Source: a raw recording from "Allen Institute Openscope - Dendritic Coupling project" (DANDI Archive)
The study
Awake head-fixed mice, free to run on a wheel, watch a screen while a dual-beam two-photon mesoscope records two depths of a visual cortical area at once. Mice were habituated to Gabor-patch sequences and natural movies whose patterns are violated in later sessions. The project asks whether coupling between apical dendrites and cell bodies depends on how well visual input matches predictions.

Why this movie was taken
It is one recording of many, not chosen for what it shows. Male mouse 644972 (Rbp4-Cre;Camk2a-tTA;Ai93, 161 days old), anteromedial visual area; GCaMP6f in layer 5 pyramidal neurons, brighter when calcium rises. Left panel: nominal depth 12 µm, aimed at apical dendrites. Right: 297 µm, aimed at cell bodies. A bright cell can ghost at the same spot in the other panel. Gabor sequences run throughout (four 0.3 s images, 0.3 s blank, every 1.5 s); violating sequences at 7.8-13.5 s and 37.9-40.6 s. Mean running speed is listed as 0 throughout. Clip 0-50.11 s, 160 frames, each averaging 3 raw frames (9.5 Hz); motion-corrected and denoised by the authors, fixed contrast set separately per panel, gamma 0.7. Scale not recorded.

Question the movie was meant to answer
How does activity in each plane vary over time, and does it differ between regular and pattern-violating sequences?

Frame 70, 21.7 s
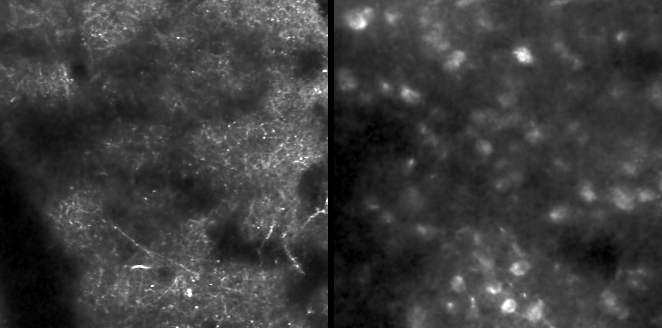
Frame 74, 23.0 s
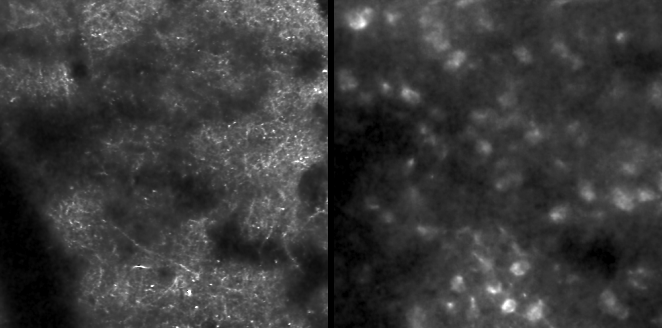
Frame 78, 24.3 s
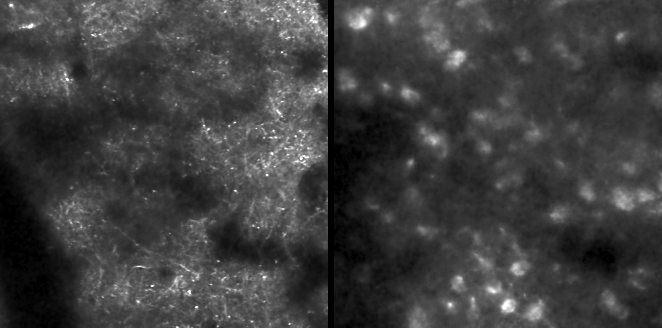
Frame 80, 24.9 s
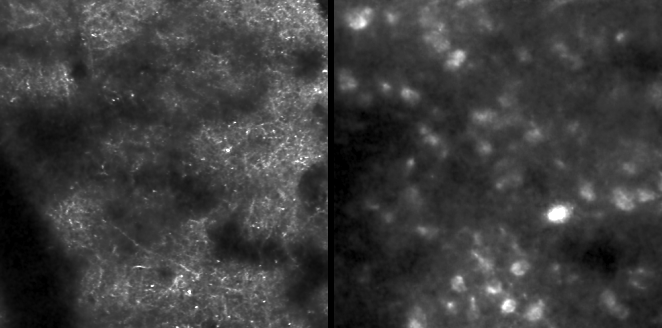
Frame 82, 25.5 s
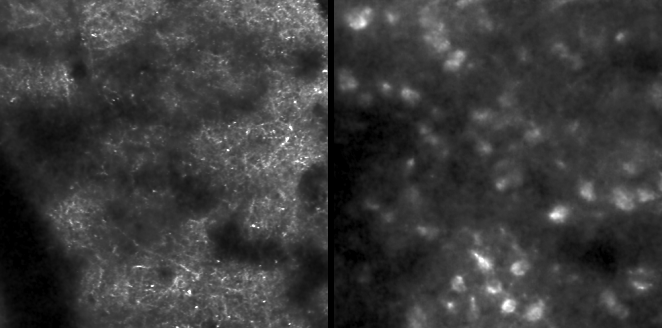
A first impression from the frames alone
Several long tuft branches light up in one sample and clear together with no clearly matching soma. Frames: at 21.7 s these branches brighten together, peak near 22.1 s and fade by 23.0 s, while the surrounding mesh and most deep somata stay steady. The sustained upper-field soma starts about 0.9 s earlier and is already falling, so it is a poor match. Established: sibling tuft branches of layer 5 cells in primary visual cortex usually rise together. Inference: this may be one cell's tuft-wide calcium event whose soma lies outside the deep plane or spiked little. Some beaded processes could instead be layer 1 axons. It is the largest dendritic event in the clip and falls in a regular sequence.

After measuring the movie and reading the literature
Surface branches and deep structures flash together once
Once in a 50-second clip, six separate surface branches lit up together, and structures in the deeper plane lit up at the same moment, so this is more likely one neuron active throughout its tree, with its cell body out of view, than a flash confined to the surface; the single event cannot prove that they belong to one cell.

What this clip cannot show comes first. The branches cannot be traced to a common trunk, no cell body is seen, spikes are not recorded, and there is one event. Outside it the branches do not correlate (median r 0.00, 1 of 21 pairs above 0.3), so shared identity rests on one coincidence.

At 21.7 s, 6 of 6 processes named or found in the surface plane and one compact spot brighten together, peak at 22.1 s and are mostly gone by 22.7 s. The image does not shift and the mesh is flat. It is the clip's largest surface event. The first reader was also right to reject the upper-field soma, already falling when the branches peak.

The first reader missed the bottom of the deep plane, where an arm, a bundle running off the edge, a strand and a compact spot brighten in the same frames. None of 151 time shifts gives as extensive a match, nor any of 76 at four thresholds with the shared spot removed. Bright surface branches leave no clear copy below, and 3 of 3 deep somata leave almost none above.

A tree-wide event in one layer 5 neuron with an unseen soma is the best reading, about 65%. Against it: the short process has a separate small spot of activity at frame 91; the deep spot peaks later than the strands and the surface spot, which weakens its reading as trunk; another multi-piece coincidence, frame 78, has no deep match. Two cells bursting together gets about 20%. 'Spiked little' is weakened, not refuted.

Could processing have made it? Averaging three frames hides lags under 0.3 s and can make successive onsets look simultaneous, but does not create the rise. Denoising probably causes the faint ramp and tail of about ten frames (inference, raw data unavailable) and might sharpen synchrony within a plane; an agreeing event in a second plane argues against invention. The excerpt, 480 of 37,456 raw frames, explains why repeats are missing. Clipping flattens peaks.

The branch set recurs in 0 of 2 neighbouring-day movies. Similar multi-piece events occur in 4 of 5 movies; 4 of 7 tested have a deep match, 3 do not. Nothing follows about prediction or violation.

The nearest paper opened, PMC6974354, already shows tuft-wide events coupled to trunk and soma in V1. Only the area and one example remain, which is ordinary.

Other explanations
1) Two or more neurons bursting in the same 0.3 s, sharing out the branches, deep spot and strands: about 20%. For: late deep spot, frame-91 rise in the short process, no second event, dense line. Against: similar time courses in 6 of 6 branches.
2) Event limited to tuft and upper dendrites with little somatic spiking (first reader's alternative): about 8%. For: soma unseen. Against: deep structures respond too; in the nearest paper almost all distal events appear proximally. Deep calcium does not prove somatic spikes.
3) Layer 1 axons explaining most of the signal: about 3%; for one or more individual processes (e.g. the long beaded one) about 10%, which can coexist with the best explanation. No test here separates axon from dendrite.
4) Motion: about 1%; constant registration within 0.05 px; an axial shift was not directly tested, but the background is flat.
5) Crosstalk as the source of the branches or deep bundle: about 1%. For the shared spot alone it is less certain, as both copies clip.
6) Denoising or averaging creating the event: about 2%; see full report.

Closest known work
Nearest: PMC6974354 (Francioni 2019; opened, passages). L5 tuft branches of one V1 neuron correlate at r=0.92 (25 fields, 14 neurons, 6 animals), about 3% of transients are branch-specific, almost all tuft events appear in the soma and ~40% of somatic events attenuate. Same: awake L5 GCaMP6, tuft branches rising with proximal compartments. Differs: V1, sparse, reconstructed, many events; here AM, dense, unreconstructed, 1 event. Left as new: only the area (AM) and one simultaneous two-plane example, which adds no principle.
PMC11677229 (opened, passages): tuft-wide events >100 um in barrel cortex L5, pieces grouped by temporal correlation. Differs: area, and no deep plane in what I read.
PMC10860604 (opened, passages): same stimulus family, V1, planes not simultaneous.
PMC7001879, PMC10192216, PMC13537764: abstracts only, not opened.

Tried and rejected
Best-pixel correlation as proof of deep match: weak (0.94 against 0.91); replaced by extent. Pixel-selected deep masks are circular; fixed box added. Whole-clip branch r of 0.91-0.98 as proof of one cell: rejected, since one transient carries it (r about 0 without it). Soma (188,54): rejected on timing. Off-field soma in the day-160 movie (~6 px further): none clear. Same branches on neighbouring days: none. Claim that all such events elsewhere have deep matches: rejected, 4 of 7. DeepInterpolation paper: not found. Not possible: raw full-rate traces, z-stack tracing, rest of the session.

